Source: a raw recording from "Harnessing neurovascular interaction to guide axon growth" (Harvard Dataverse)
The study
The authors grow microvessels from human brain endothelial cells (hCMEC/D3, unlabelled) and GFP-labelled human brain pericytes in a collagen/hyaluronan hydrogel inside a microfluidic device, and test their barrier function. No neurons are described in this assay.

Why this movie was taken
It is one of several stage positions in a dye-perfusion barrier assay, recorded with or without thrombin so that dye inside and outside lumens could be compared. Here the gel is high-hyaluronan, cultured under flow to day 5; 4-kDa FITC-dextran with 10 U/mL thrombin (used to challenge the barrier) is perfused through the gel, outside the vessels, at 1 µL/min according to the file name. A single confocal plane is shown; grey is 488 nm fluorescence, combining GFP (bright cells) and dextran (diffuse). Dye-excluding cells or lumens look dark. 59 frames, 60 s apart, 0-58 min; 1.66 µm/pixel, field about 1.3 mm wide. Perfusion onset is unrecorded. Contrast is fixed (gamma 0.7), the detector saturates in places, and frames are not registered, so drift can move cells or take them out of the plane. The field need not contain a lumen.

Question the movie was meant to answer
How does dextran distribute over time between the gel and any vessel lumens when thrombin is present?

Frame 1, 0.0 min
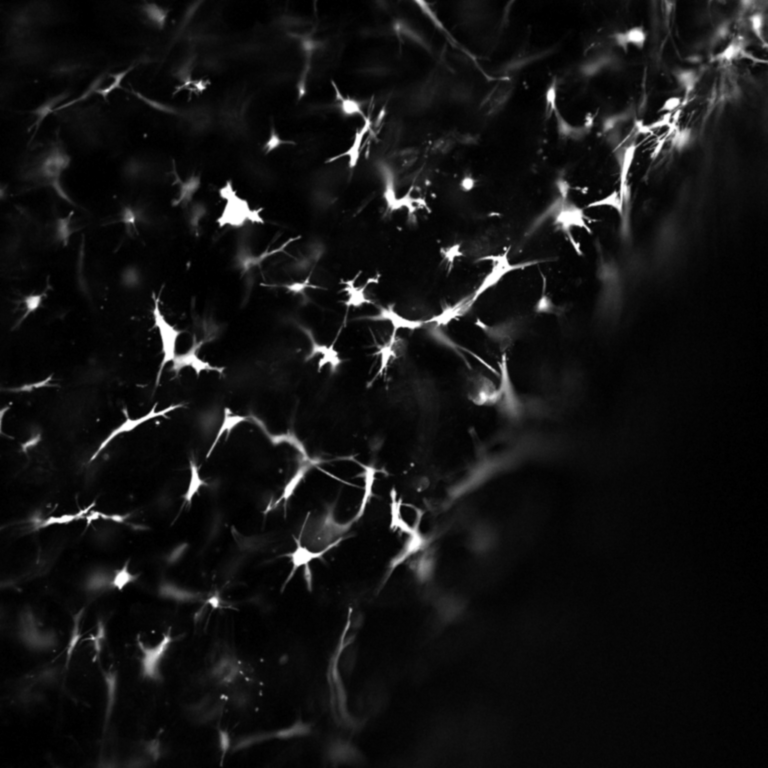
Human brain pericytes and brain endothelial cells share this collagen/hyaluronan gel as a simplified vessel wall. Endothelial cells can line lumens and limit passage through their junctions, while pericytes normally wrap and steady them. Only the pericytes carry GFP, so any endothelial tube is invisible here and would have to reveal itself by excluding dye. Thrombin, in other endothelial work, cleaves PAR1, raises calcium and RhoA-driven contraction, and opens junctions within minutes to tens of minutes. The test is whether 4-kDa dextran, small enough to move readily through a hydrated gel, stays outside lumens or leaks in.

At this moment the dye has not detectably arrived: the spaces between cells are as dark as the cell-free region, so the signal is essentially all pericyte GFP. The pericytes have spread in three dimensions, with stellate bodies, fine branched processes and several end-to-end chains, suggesting adhesion to the matrix; a few are compact or rounded. Some chains may follow hidden endothelial tubes, but pericytes also link up on their own, so no lumen can be identified yet. Blurred, elongated pericytes lie along the border of the populated zone. The dark expanse beyond is probably a fluid channel or the gel's edge, though cell-free gel would look the same.

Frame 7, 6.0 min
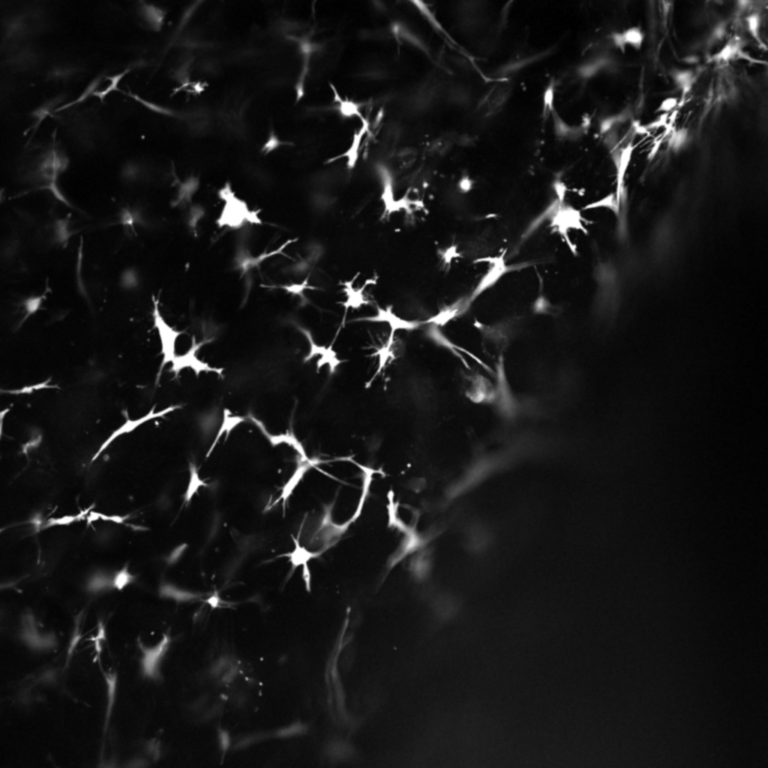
The dextran has probably begun to arrive. The cell-free region, strongest toward its lower part, gains a faint, smooth haze that appears within a single minute at 2 min and then deepens only slowly, as a small leading amount of tracer in fluid or open gel would. This favours, but does not prove, the earlier idea of a fluid channel beside the populated gel. Between the pericytes the matrix is still nearly dark, so little tracer has penetrated, and lumen exclusion or leak cannot yet be judged. Thrombin was perfused with the dye, so it too has probably barely reached these cells.

The pericytes keep their stellate shapes and chains, with no obvious rounding or retraction. Those near the upper border shift inward together by about 5 µm, while those deep in the lower gel move only 1-2 µm. That graded motion suggests the soft matrix is yielding slightly, perhaps to perfusion pressure, though shared cell traction could do the same. Some border cells also blur, so a change of focal depth contributes.

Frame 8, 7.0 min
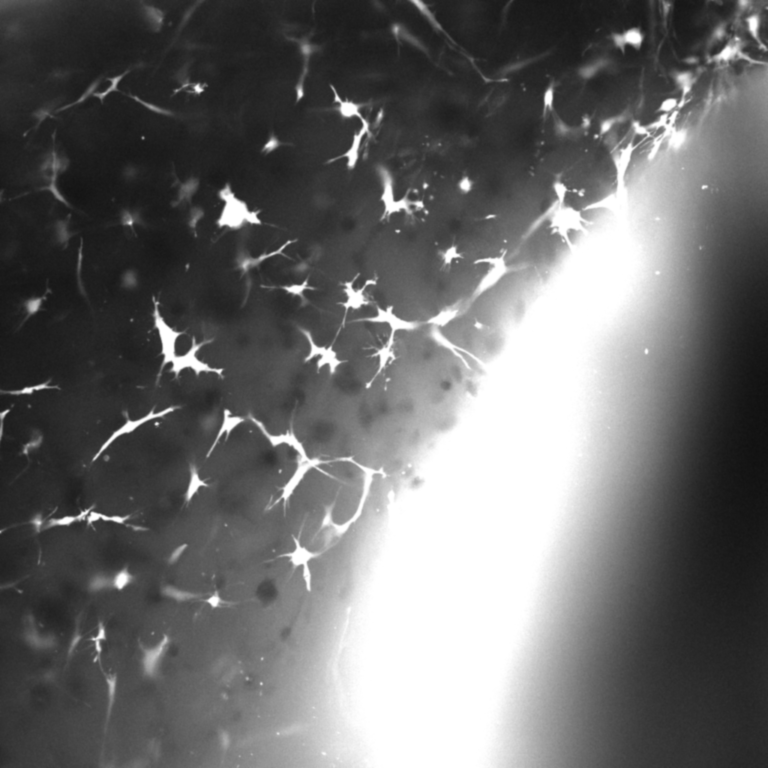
The main dextran front has now reached the gel, and thrombin presumably came with it. Within a minute the tracer fills a saturating band along the border of the cell-populated gel, while the far side stays much dimmer. An abrupt, scalloped inner edge and a smooth outer fade suggest a dye stream running beside undyed fluid, strengthening the fluid-channel idea.

Dextran is also entering the matrix, where the haze falls off away from the channel. It extends several hundred micrometres, farther than diffusion alone should carry a 4-kDa tracer in a minute, so pressure-driven flow, dye arriving above or below, or stray light from the saturated band probably adds to it.

The haze reveals scattered roundish dark patches lacking GFP, probably unlabelled endothelial cells or clusters excluding dye. Small lumens in cross-section are possible, but no continuous tube is evident. Pericytes away from the glare keep their processes and chains, so they show no visible contraction yet.

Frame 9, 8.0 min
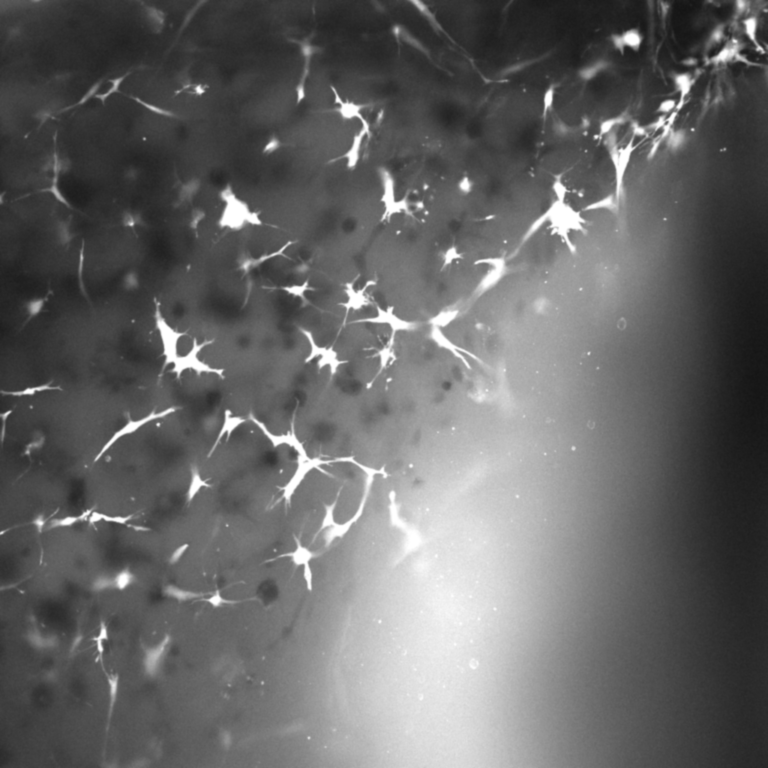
The concentrated dextran pulse has thinned within a minute, while tracer keeps building up deeper among the pericytes. The saturated band has become a broad gradient, probably because the dye stream was diluted or shifted by flow. Specks in the cell-free zone change position between frames, as suspended debris in moving fluid would, which supports a channel. The deeper matrix brightens even as the band fades, so stray light cannot explain most of that haze. The rapid rise favours flow through the gel, or dye arriving above or below, over diffusion alone from the border.

Dark, GFP-negative patches now stand out across more of the gel, and a few look elongated or joined by thin dark strands. These are probably unlabelled endothelial cells or cords excluding dextran, but a single plane cannot show whether any has a lumen.

Border pericytes emerge from the glare still spread and linked, so neither the dye surge nor presumed thrombin exposure has visibly detached or contracted them.

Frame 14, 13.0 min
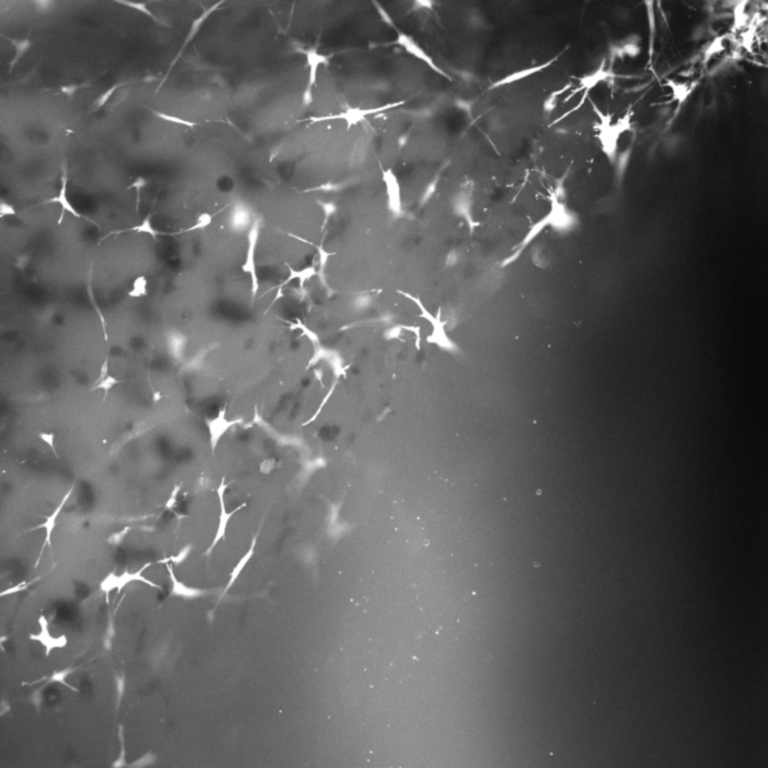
Dextran is evening out between channel and gel. The matrix deep among the pericytes roughly doubles its tracer signal in five minutes, while the dye stream holds a reduced, fluctuating level until 12 min and then falls, so the earlier contrast across the border is largely lost. The gel is probably now fed by slow flow and diffusion, with the channel pulse diluted or displaced.

The cell-bearing gel itself is now moving. Deep pericytes shift together by some 15-18 µm toward the channel while border cells move about 5-9 µm, so the network appears to draw together by about 2% in this plane. The motion picks up within a couple of minutes of dye and presumed thrombin arrival. Thrombin does tighten collagen gels holding other contractile cells within 30 min (uterine smooth muscle, PMC2645409), so cell traction is possible here, but flow pressure or gel compaction could do the same.

The optical plane moves too: border cells blur in place while other fully spread cells sharpen nearby, which is not detachment. Because different cells come into view, contraction of individual pericytes can be neither shown nor excluded.

Dark, GFP-negative patches still exclude dye, as intact cells or sealed cords would, with no dye-filled tube, so lumen leak cannot be judged.

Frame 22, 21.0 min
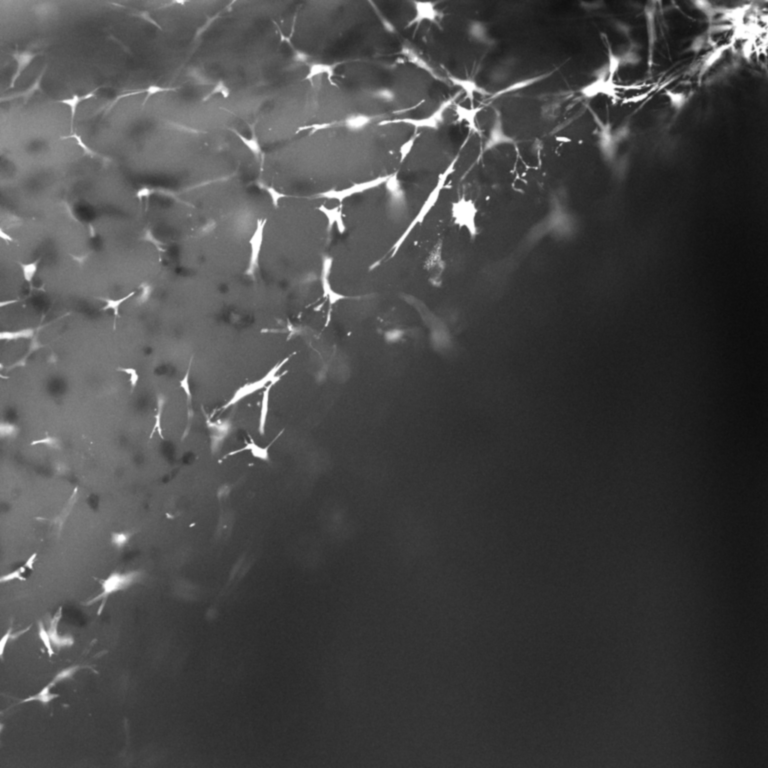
The dextran gradient has reversed: the gel now holds more tracer than the neighbouring fluid. The crossover comes at about 14-15 min, as the dye stream fades mostly between 14 and 18 min with its drifting specks, while the matrix deep among the pericytes loses little. Fluid exchanges quickly in a channel, whereas a hydrogel releases dye slowly, so the matrix probably acts as a reservoir. The far side brightens slightly, so mixing or a shifted stream may contribute. Gel nearest the border dims by a third or more, consistent with dextran washing back out, but the lower border cells also leave the optical plane, so less gel may lie in the imaged slice there.

The gel keeps drawing together. Deep pericytes shift another 10-17 µm toward the channel, slowing by the end, and the apparent in-plane convergence reaches roughly 4-5% since the start. That timing fits a slow contractile response to thrombin, but pressure or gel compaction remain possible and the plane is still moving.

Dark, GFP-negative patches still exclude dye, some elongated, but none forms a traceable lumen, so barrier leak remains untested here. Pericytes stay long, branched and linked, so any traction is not accompanied by widespread collapse. A few beaded, granular cells near the border may be damaged, but similar ones were present at 13 min.

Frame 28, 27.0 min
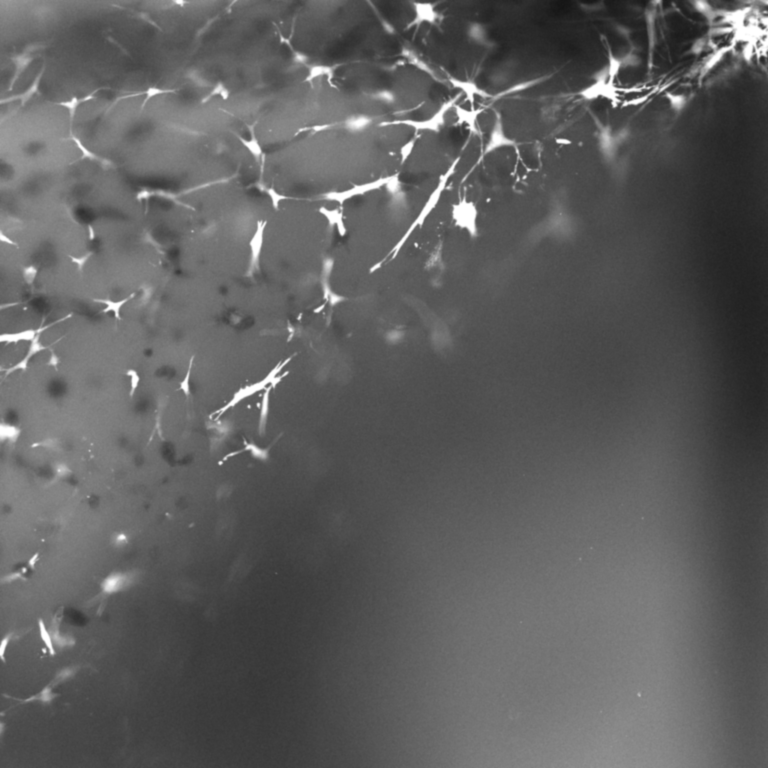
A second wave of dextran is entering the presumed channel, this time on the side away from the gel. Tracer there rises slowly until about 23 min, then climbs steadily from the lower end, and a few drifting specks reappear with it, as renewed or redirected perfusion would produce. This partly undoes the reversed gradient, and it supports a shifting, uneven dye supply over a simple one-way washout. The far limit stays straight and dark, perhaps a device wall or a separate undyed stream.

A dimmer zone still separates this wave from the tracer-filled matrix. The gel holds nearly the same haze, so it is probably still keeping dextran from the first pulse and has gained little from the second.

The gel's inward motion comes to a stop. Deep pericytes shift only about 4 µm over these six minutes and are nearly still by 27 min, so whatever drew the network together, traction or pressure, has reached a balance with the matrix.

Dark, GFP-negative patches remain unfilled about 20 min after dye arrival, consistent with intact cells, but no lumen is traceable. Pericytes stay branched and linked; some sharpen while others blur, so a slowly moving focal plane explains their changed look better than retraction of single cells.

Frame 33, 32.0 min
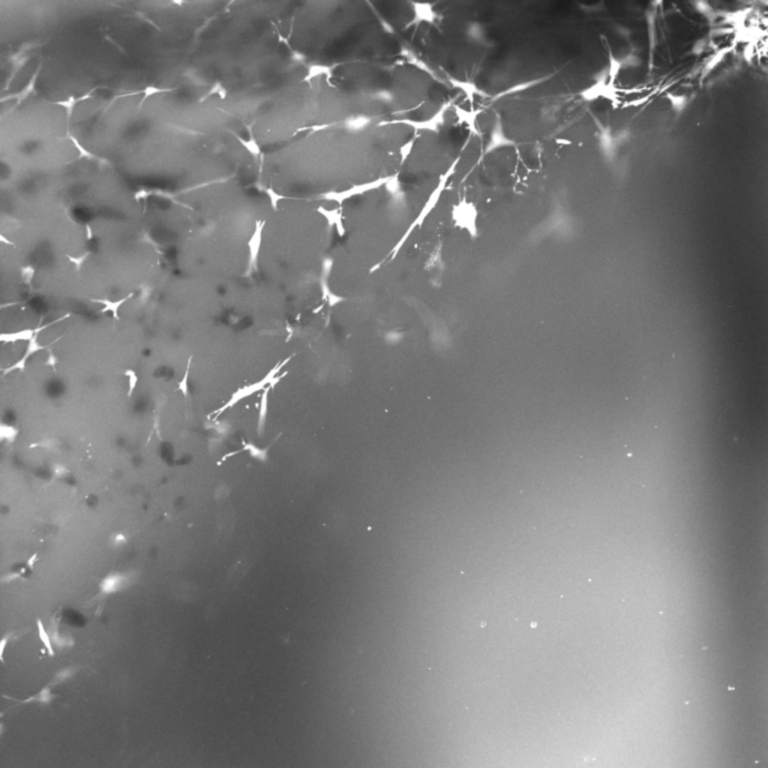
The second dextran wave keeps building, so the presumed channel again holds more tracer than the gel, undoing the reversed gradient. The rise is not smooth: tracer climbs until 30 min, pauses at 31 min, then jumps by about a quarter in the last minute, when drifting specks also become more numerous. That looks like a small surge in an unsteady perfusion. The matrix brightens by about a quarter to a third over the five minutes. Some of this is probably new dextran, but a dimmer zone still separates gel and wave, so supply from above or below, or scattered light, could contribute.

The focal plane is steadier now, so the same pericytes can be followed: they keep their branches and contacts, with no visible retraction. Strong contraction of single cells is therefore not under way here. The earlier inward drift of the gel has now reversed: deep pericytes move back by about 4 µm, away from the channel, while border cells hardly move, as an elastic matrix would when traction or pressure eases.

The GFP-negative patches still exclude dye. A broad dark zone behind the upper pericyte chains also stays poorly filled, but it could be a device structure or less-permeated gel, so it cannot be called a lumen.

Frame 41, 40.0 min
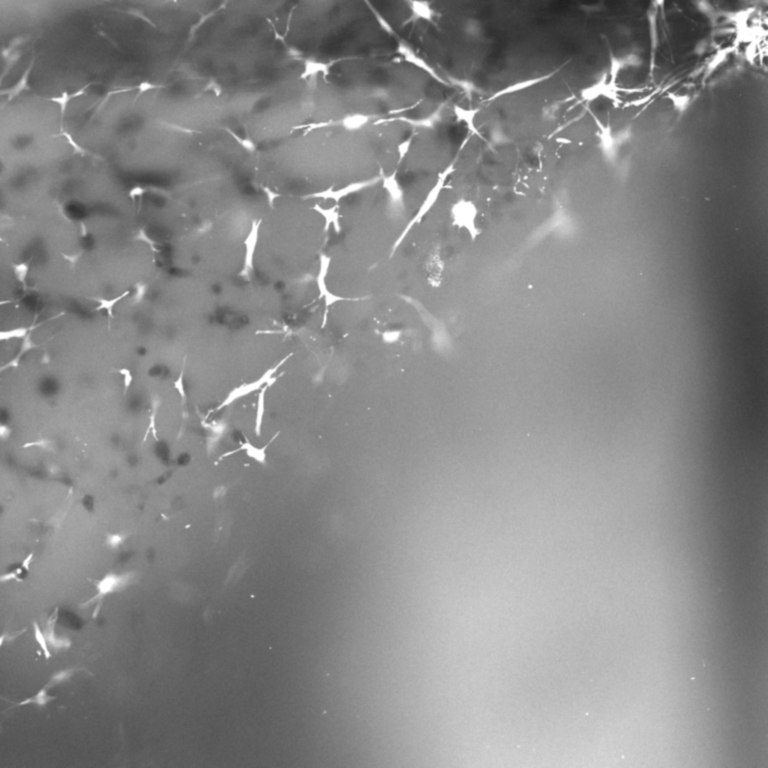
The second dextran wave appears to crest and then level out. The lower channel brightens until about 35-37 min, then dims slightly while tracer gains farther along the channel and toward the gel border, so the dye becomes more even. Drifting specks are densest around 36-38 min and scarce by 39-40 min, suggesting another change in flow or supply. Deep in the gel the haze hardly changes, but the outer matrix and the strip along the lower border gain about a fifth to a third, so some dextran is probably entering from the channel side, unless scattered light or the moving plane accounts for it.

Deep pericytes and neighbouring dark patches move together by roughly 10 µm away from the channel, while many border cells move less. Shared, graded motion favours gel deformation over migration. It continues the recoil from the earlier inward drift, and the network spreads by about 1% in the plane, so easing cell traction or flow pressure could drive it.

Some border pericytes sharpen as deeper ones fade, so focus is drifting again, back toward planes seen earlier. One long process looks shorter, but its faint tip remains in place, arguing against retraction. The network stays branched. Dark patches remain unfilled about 33 min after dye arrival, but none shows a traceable lumen, so thrombin's effect on the barrier remains untested here.

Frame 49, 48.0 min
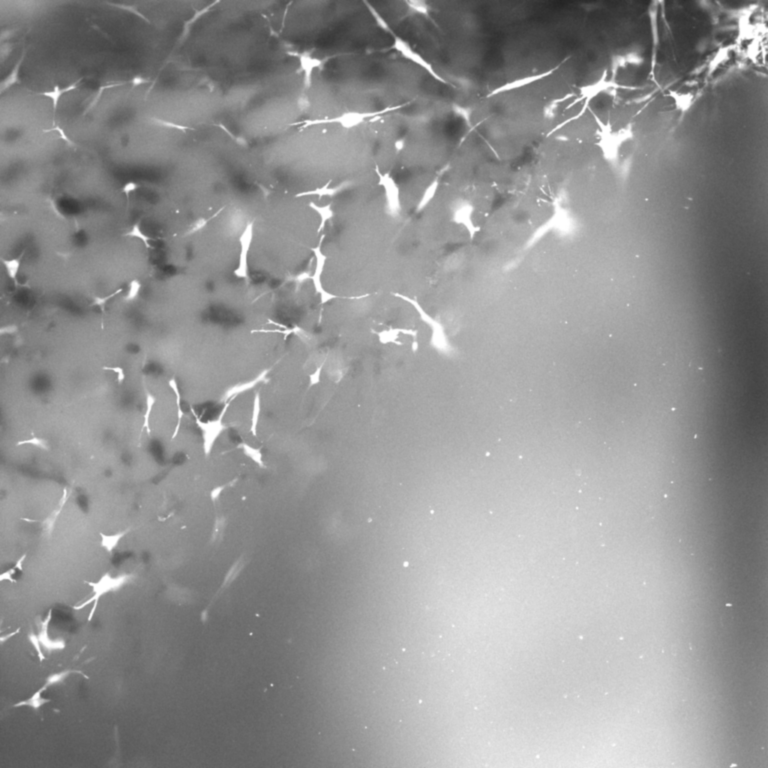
The channel's dextran supply strengthens again, so the levelling at 40 min was probably a pause rather than the end of the second wave. Drifting specks become common from about 42 min, and tracer in the lower channel climbs most clearly by 47-48 min, consistent with renewed flow. The matrix brightens only slightly, and the dimmer zone along the lower gel border persists, so little of this dye has detectably entered from that side.

Deep pericytes and the dark patches between them move together by another 9-15 µm away from the channel, while several border cells move only about 3 µm, supporting continued slow recoil of the gel. Cells recognisable at both 16 and 46 min now lie farther apart across the gel, so the matrix itself is spreading and a change of plane alone does not explain the shift.

Pericytes facing the channel sharpen as the long-processed cells behind them fade. One long process seems to break up, but its faint trace remains, so loss of focus explains this better than retraction. Newly focused GFP-negative patches abut pericytes, perhaps endothelial-pericyte contacts. About 40 min after dye arrival they still exclude dextran, but without a traceable lumen, this says nothing about thrombin-induced leak.

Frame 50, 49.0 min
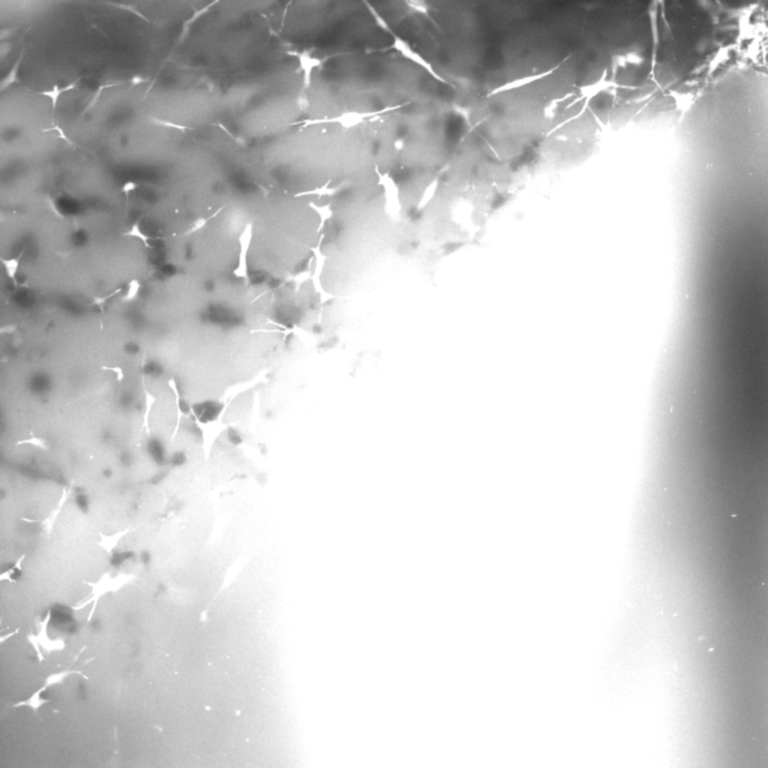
A third and apparently much larger dextran pulse has reached the gel, so the dye supply comes in bursts, and the slow rise at 48 min may have been its leading edge. Within a minute tracer saturates most of the channel and hides many border pericytes in glare. Its far side still grades into dimmer fluid, consistent with side-by-side streams. The formerly dim strip along the lower gel border fills too, and its shifting specks suggest it is partly fluid.

The matrix brightens most near the channel. Flow into the gel or scattered light probably adds to diffusion, because the haze reaches farther than a minute of diffusion should carry it. The zone behind the upper chains stays dark, suggesting poor access.

GFP-negative patches stand out more sharply, and new ones appear beside border pericytes, so these cells or cords still exclude dextran. No lumen is traceable. Pericytes outside the glare keep their shape, but one minute is too short to judge a response to any fresh thrombin.

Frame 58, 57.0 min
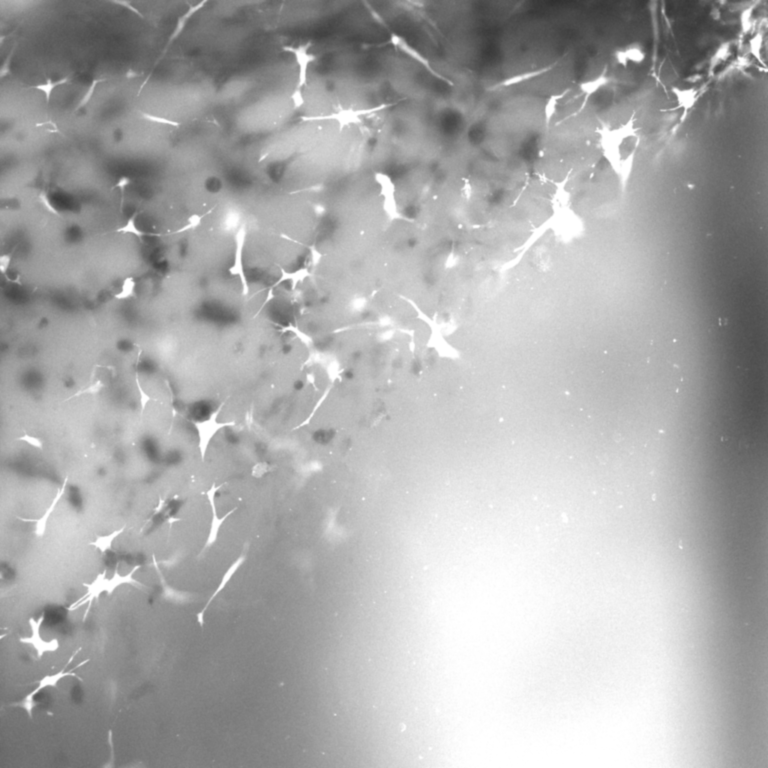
The third dextran pulse peaks briefly but leaves more tracer everywhere. Most of the glare is gone within a minute or two and the border is visible by 51-52 min, then change is slow. Unlike after the first pulse, the channel does not empty: a concentrated stream persists in its lower part, away from the gel, and stays brighter than the matrix. The gel, for its part, sheds some of the pulse, most near the border, and settles about a quarter above its earlier haze. Only the strip along the lower border falls below the adjoining matrix. Supply therefore seems to have continued, so this interval cannot show whether gel outlasts channel as a store.

Border pericytes emerge spread, with long processes, so about eight minutes of presumed renewed thrombin exposure has not collapsed them. Several cells sharpen in place as focus drifts, so subtle contraction could be missed. Deep cells shift together by about 12 µm away from the channel, at much the same pace as before the pulse, so fresh dye, and presumably thrombin, did not set off a second inward drift.

An elongated GFP-negative patch flanked by pericyte processes also sharpens, perhaps an endothelial-pericyte contact. A pale granular body nearby could be a damaged cell. Dark patches still exclude dextran some 50 min after its arrival, but without a traceable lumen, barrier leak remains untested.

